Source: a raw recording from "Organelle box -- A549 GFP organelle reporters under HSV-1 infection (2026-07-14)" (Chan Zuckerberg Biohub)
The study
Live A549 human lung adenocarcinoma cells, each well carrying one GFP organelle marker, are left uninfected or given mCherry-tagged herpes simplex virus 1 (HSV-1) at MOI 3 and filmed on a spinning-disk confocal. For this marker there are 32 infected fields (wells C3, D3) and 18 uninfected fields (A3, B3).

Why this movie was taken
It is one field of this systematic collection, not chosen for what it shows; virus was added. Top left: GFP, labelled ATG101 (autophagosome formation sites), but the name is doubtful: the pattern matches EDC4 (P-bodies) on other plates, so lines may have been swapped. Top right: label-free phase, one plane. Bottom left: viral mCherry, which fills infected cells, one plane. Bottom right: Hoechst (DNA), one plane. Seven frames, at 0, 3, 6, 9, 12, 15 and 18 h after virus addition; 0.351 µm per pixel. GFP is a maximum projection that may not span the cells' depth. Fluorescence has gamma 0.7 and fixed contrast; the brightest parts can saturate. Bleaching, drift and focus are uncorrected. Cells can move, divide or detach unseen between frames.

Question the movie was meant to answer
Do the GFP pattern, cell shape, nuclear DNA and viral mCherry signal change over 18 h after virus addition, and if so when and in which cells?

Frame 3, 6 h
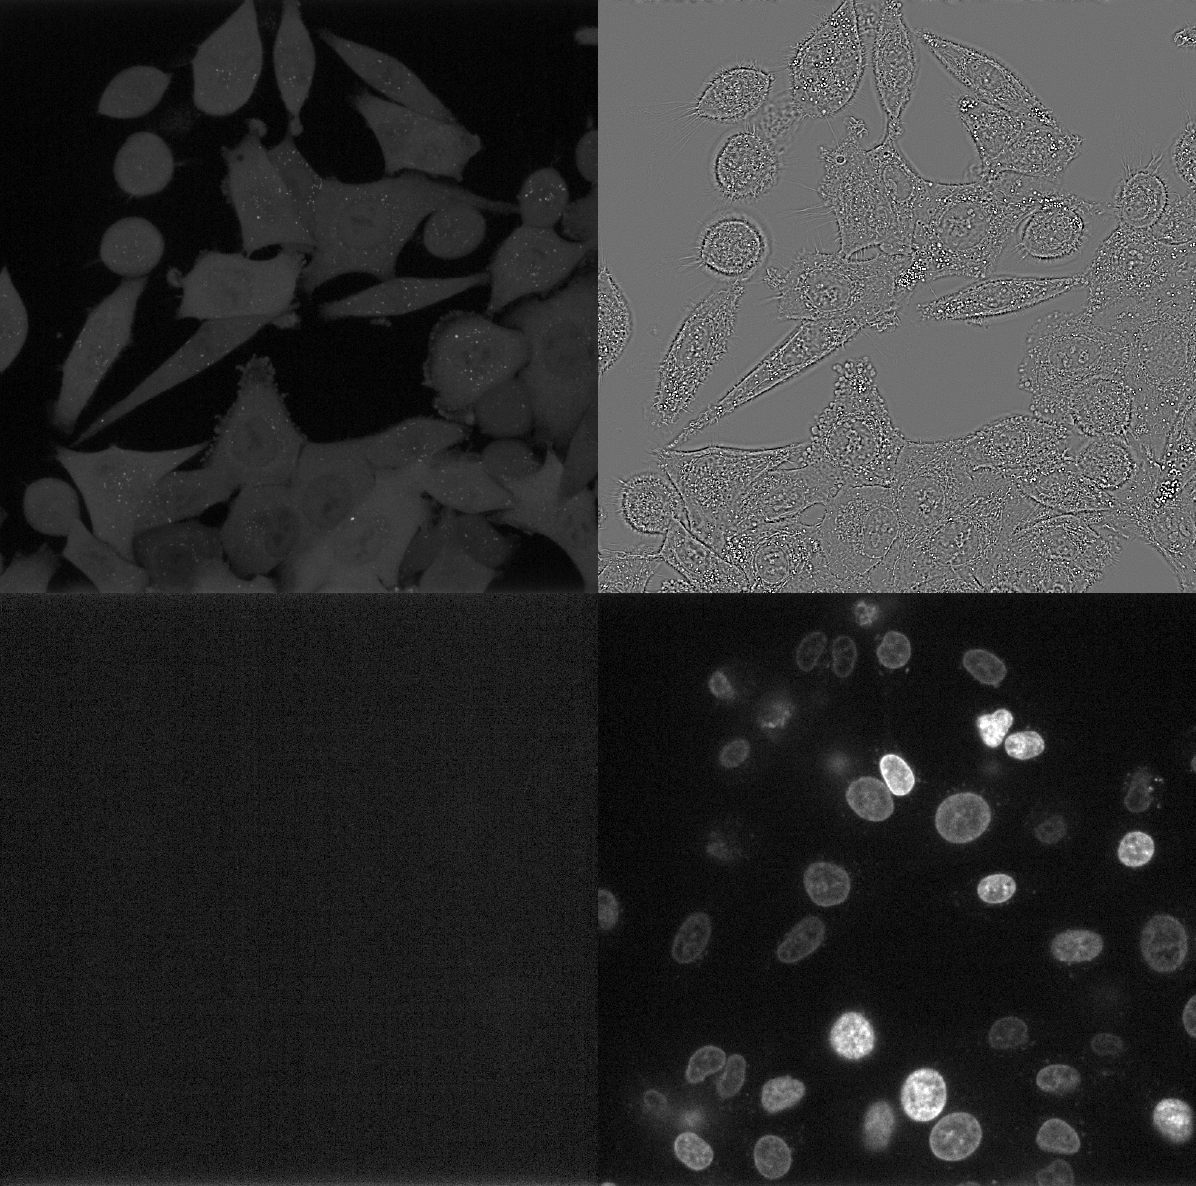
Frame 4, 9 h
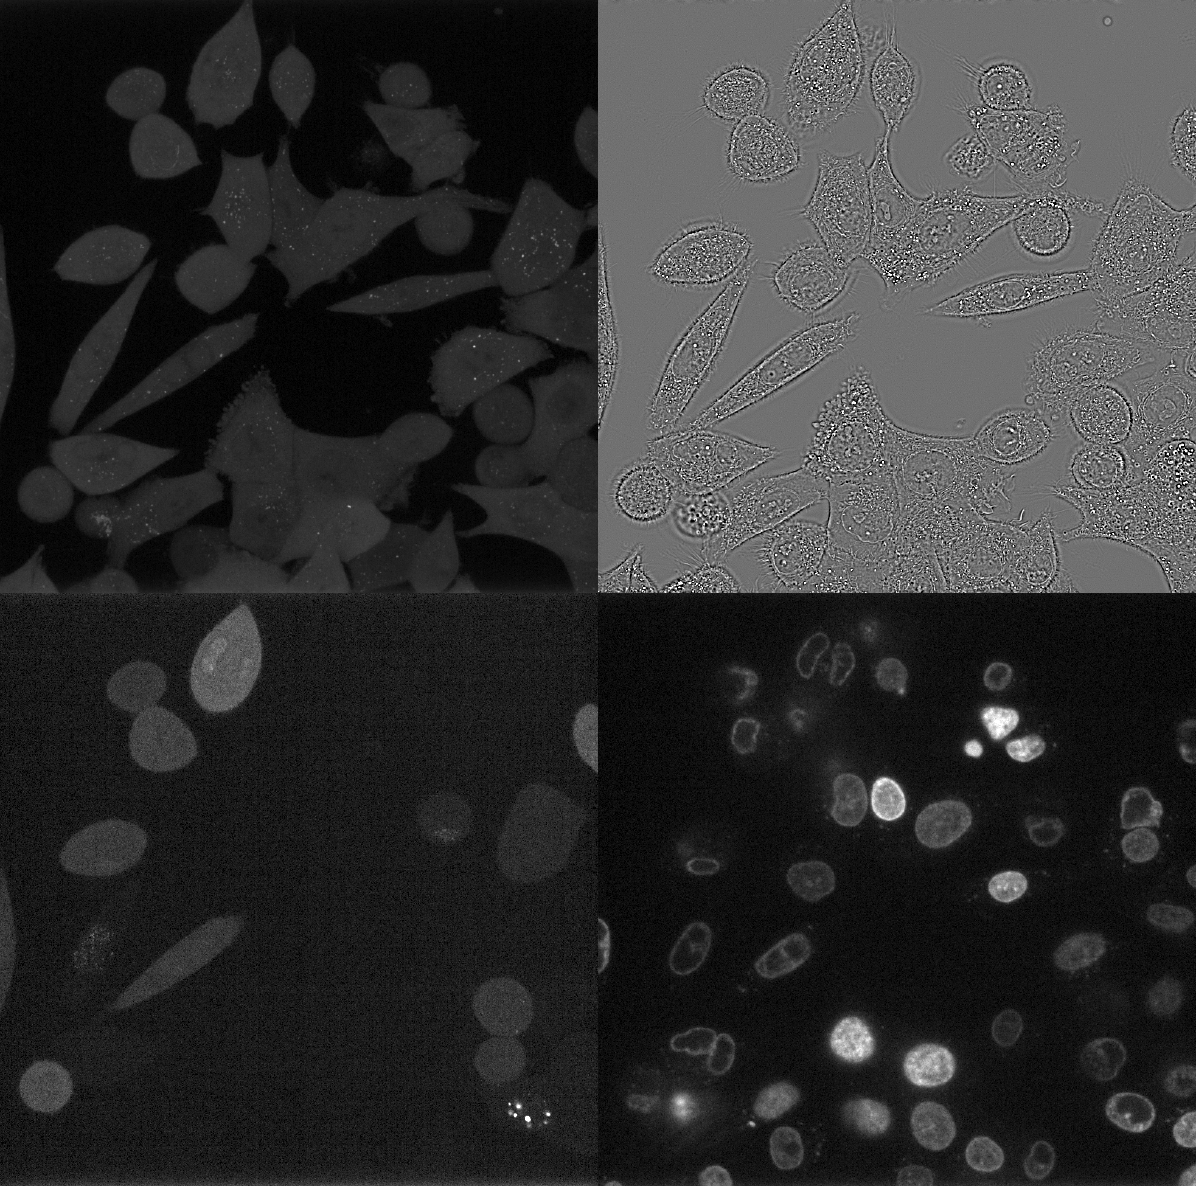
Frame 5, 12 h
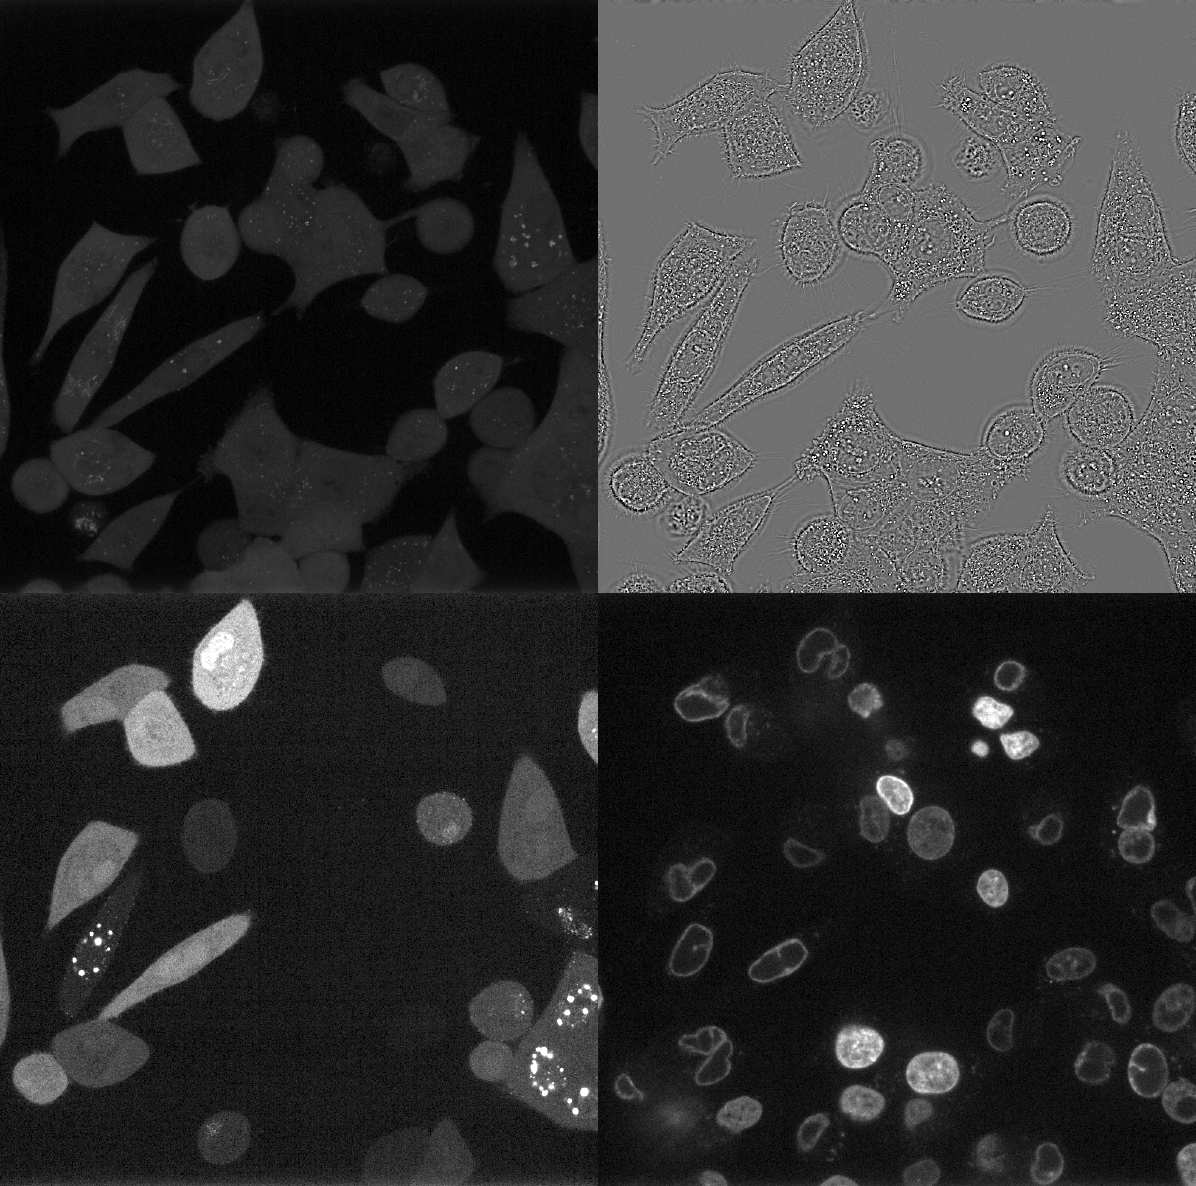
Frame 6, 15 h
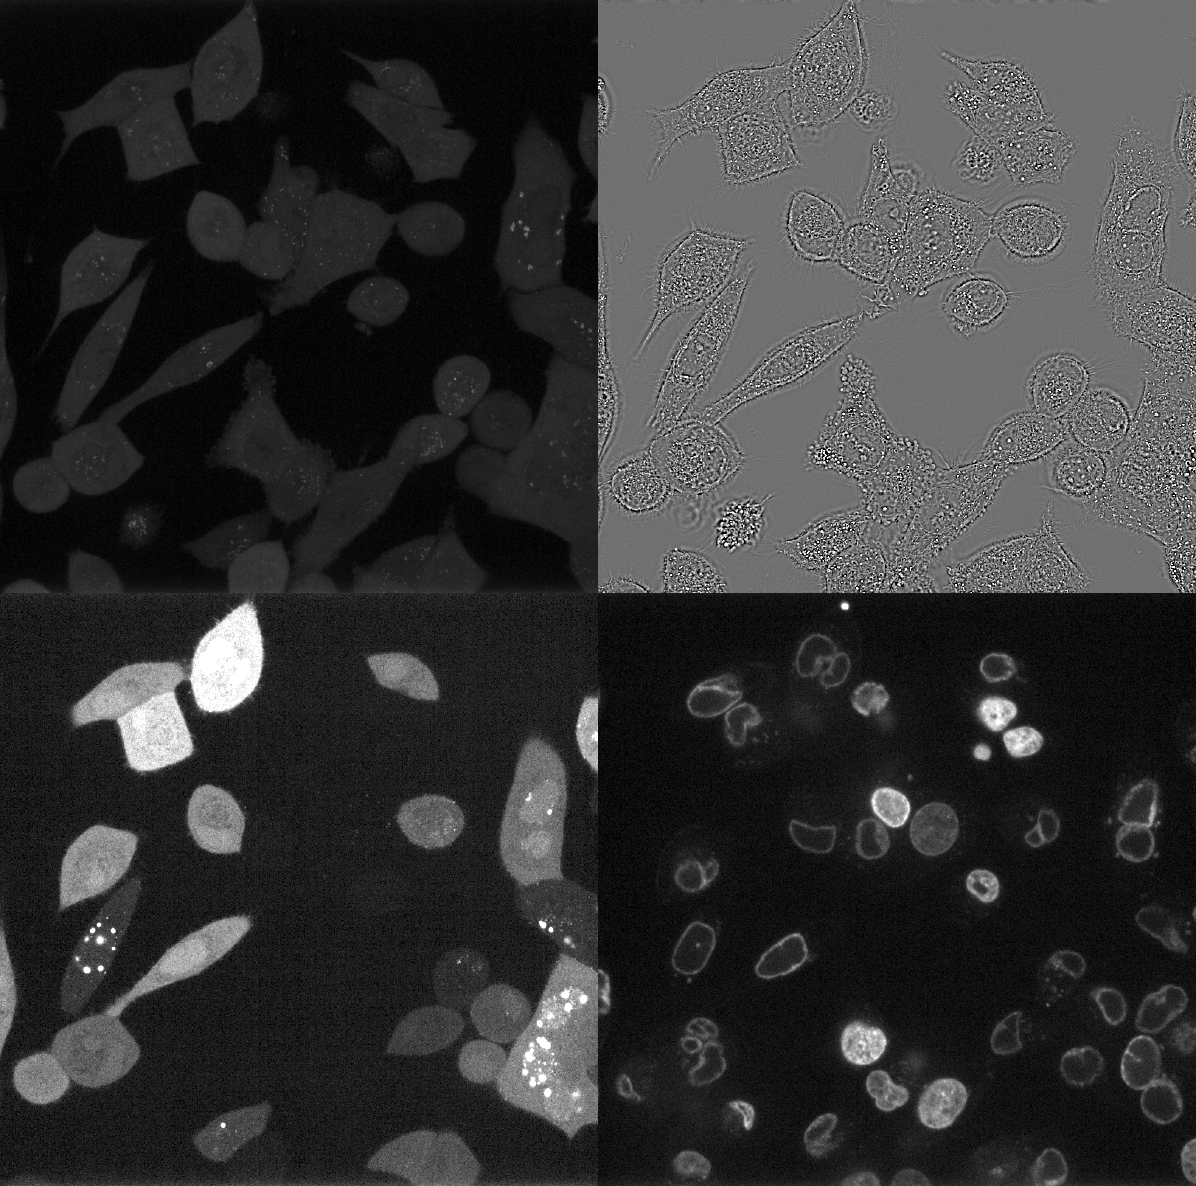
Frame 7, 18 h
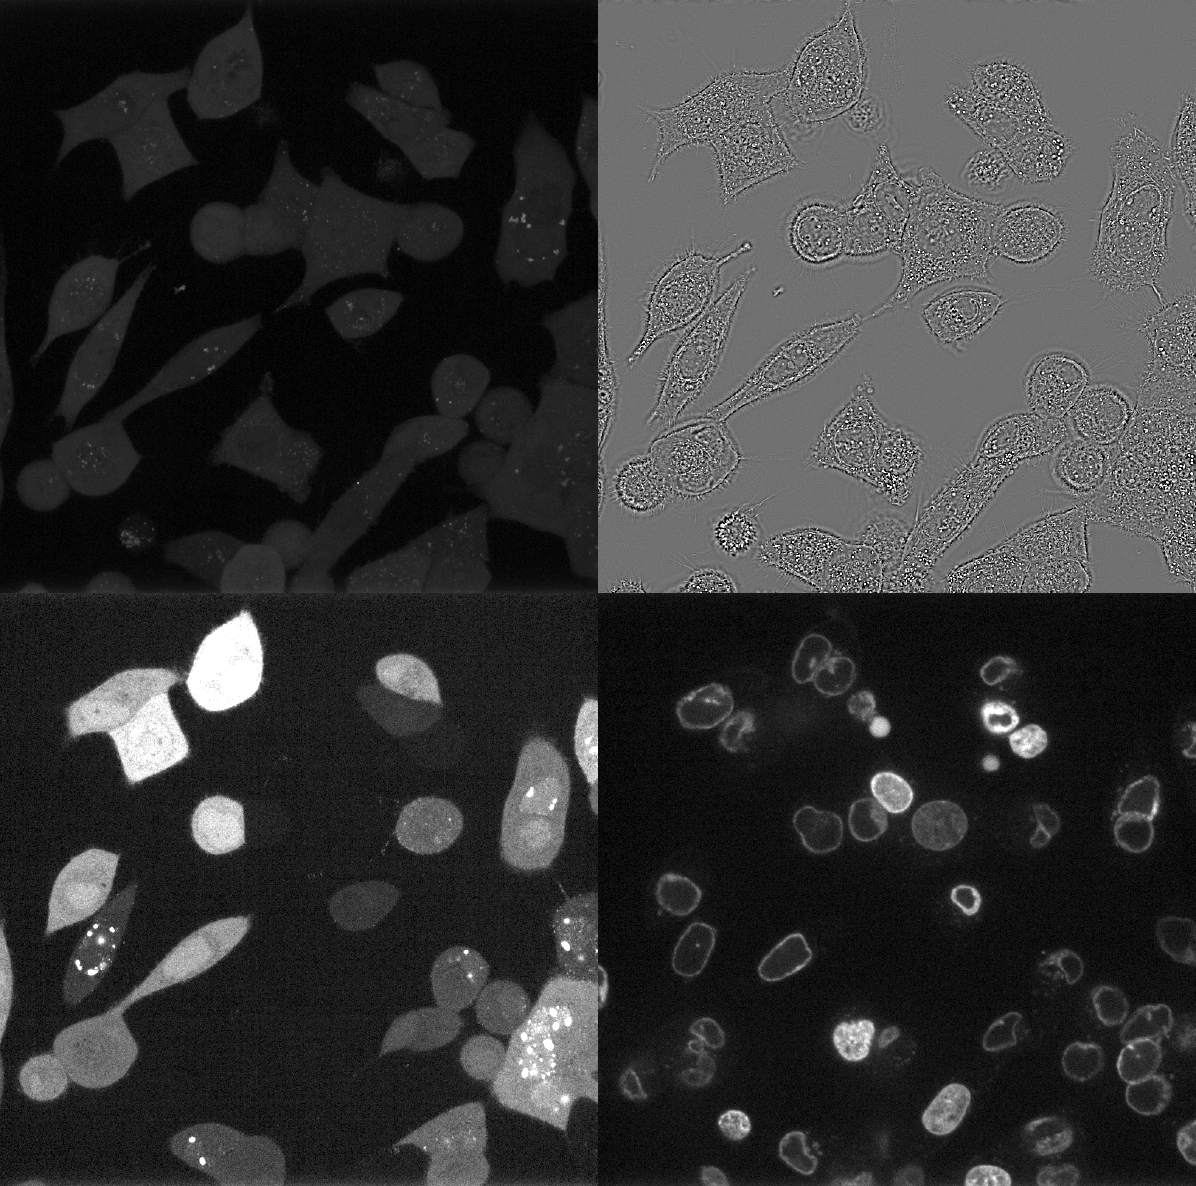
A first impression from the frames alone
The GFP-tagged protein briefly forms fibres or a branching network in infected cells, then returns to dots in the spindle. Seen: a thin curved GFP fibre in one of the upper rounded pair at 9 h; a fine branching network on both sides of the spindle's nucleus at 12 h, replaced by scattered dots at 15 h; short fibres in two upper mCherry-positive cells at 12 h. The notes record similar networks in other infected fields and none in two uninfected fields. Known: neither P-body nor autophagosome-initiation proteins are normally expected in extended networks. Inference: infection transiently moves this protein onto a membrane or filament system, or makes it assemble into filaments. The doubtful line identity and 3 h sampling leave the structure open.

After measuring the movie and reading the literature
Infected cells briefly show a glowing tubular network
In wells given herpes virus, 11 of 84 sampled lung-cell views showed a tagged human protein drawn out into threads or a branching network around the nucleus, against 0 of 60 uninfected views, and in 7 of the 8 that could be followed the threads were largely gone three hours later.

What could not be tested comes first: there is no organelle marker, free-GFP line, confirmed tag or stressed uninfected control, so cause and structure remain inference. 

The GFP-tagged protein normally appears as a diffuse pool with small dots. In the main movie a spindle-shaped cell has dots at 6 and 9 h, a branching mesh capping both ends of its nucleus at 12 h, and mainly dots again at 15 and 18 h; its longest connected object goes 24, 11, 43, 13, 18 pixels. The curved fibre at 9 h and short fibres at 12 h in upper cells are also real. The first reader saw correctly.

All three other infected fields opened, two of them in another well, show the same. In D3_0 one cell passes from dots to a mesh about 17 by 14 µm and then almost nothing: 11, 164, 3 pixels. Because field-wide detectors failed to separate conditions, I scored 144 shuffled, code-masked views from 9-15 h. Threads appeared in 10 of 48 mCherry-positive and 1 of 36 mCherry-negative views from infected wells, and 0 of 60 uninfected views. Masking was imperfect, since shape hints at condition and I knew some cells; with two wells per condition the difference is strong but descriptive.

The network is usually brief. Of the 11 scored cells none had clear threads one frame earlier; of the 8 with a later frame, 7 had lost them or returned to dots and 1 kept short fibres. My first impression that the network marks the onset of viral mCherry held in five hand-picked cells, but about half of the masked hits already had mCherry one frame earlier, so I drop any tight timing claim. One strong network cell stayed essentially mCherry-negative.

A maximum projection can join dots into lines or lose part of a cell, but does not readily create smooth branching tubules, and crowded control dots did not score. mCherry and Hoechst show no matching mesh.

The best explanation, an inference, is brief recruitment onto a tubular perinuclear membrane; filament assembly, dots aligning on a virus-elongated organelle, and a non-specific stress response remain open.

There is no source paper and the record reports no such result. The nearest opened paper ties HSV-1 and STING to LC3 lipidation on ERGIC membranes (PMC9417302); another shows elongated perinuclear mitochondria in infection (PMC11045090). What remains new is a short-lived network of this tagged protein in single live cells.

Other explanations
(1) Self-assembly of the tagged protein or binding to cytoskeleton: for - long curved fibres beside nuclei; against - branched mesh and polar clumps look more like membrane. About 20%.
(2) Dots lining up or fusing along an organelle that HSV-1 itself elongates, without new recruitment: for - beaded stretches; against - D3_0 A goes from few dots to a 164 px mesh to none. About 12%.
(3) Projection, focus or folded-edge artefact of rounding: about 4%. GFP is a maximum projection, which can join dots at different depths into apparent lines and can miss part of the cell, so disappearance could in part be loss from the imaged depth. It does not readily make smooth branching tubules, and control views with crowded dots (e.g. B3_0) did not score.
(4) Bleed-through: under 2%; no matching mesh in mCherry or Hoechst.
(5) Rounding, low density or stress rather than virus: not excluded. Infected wells differ in both, one network cell was mCherry-negative, and no stressed uninfected control exists.
(6) Contaminating cells: wells contain odd bright cells, and hit 278 is a dim cell; most network cells have the ordinary pattern beforehand.

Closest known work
Nearest opened: PMC9417302 (passages): DNA/cGAMP and HSV-1 stimulate LC3 lipidation, with STING-containing ERGIC as membrane source, independent of ULK kinases. Same: HSV-1 and an autophagy protein on Golgi-region membrane. Left as new: a short-lived tubular network, in single live cells, of a protein labelled ATG101 (or EDC4).
PMC11045090 (opened, passages): HSV-1 makes mitochondria thin, elongated and perinuclear by 8-12 h in MEFs. Same: virus, timing, shape. Differs: mitochondria themselves, progressive not brief.
PMC11535212 (opened, passages): GFP-LC3B moves onto the Golgi under Golgi stress without the ULK complex. Differs: no virus in the passages read.
PMC8262985 (abstract only): HSV-1 uses recycling endocytic membranes for envelopment.
PMC13086666 (abstract only): tubular LC3-positive structures as a sign of LC3 conjugation to single membranes under tributyltin; similar shape, no virus.
PMC12637519 (abstract only): ATG13:ATG101 inserts into membrane.
PMC9987799 (abstract only): EDC4 in P-body assembly; no filaments in the abstract.

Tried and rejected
Three field-wide detectors failed to separate conditions: false hits on ruffles, borders, dot clusters and bright contaminating cells. The ranking put three visible networks in its top 32 windows, but it also ranked control dot clusters first. Checks returned no output. Rejected or narrowed: 'tightly timed to mCherry onset' (about half of the code-masked hits already had mCherry one frame earlier); 'only in mCherry-positive cells' (1 of 36 negatives scored); 'always brief' (1 of 8 followed kept fibres; 3 of 11 had no later frame); 'returns to dots' is not universal (D3_0 A ends almost dot-free). The membrane or filament could not be identified.

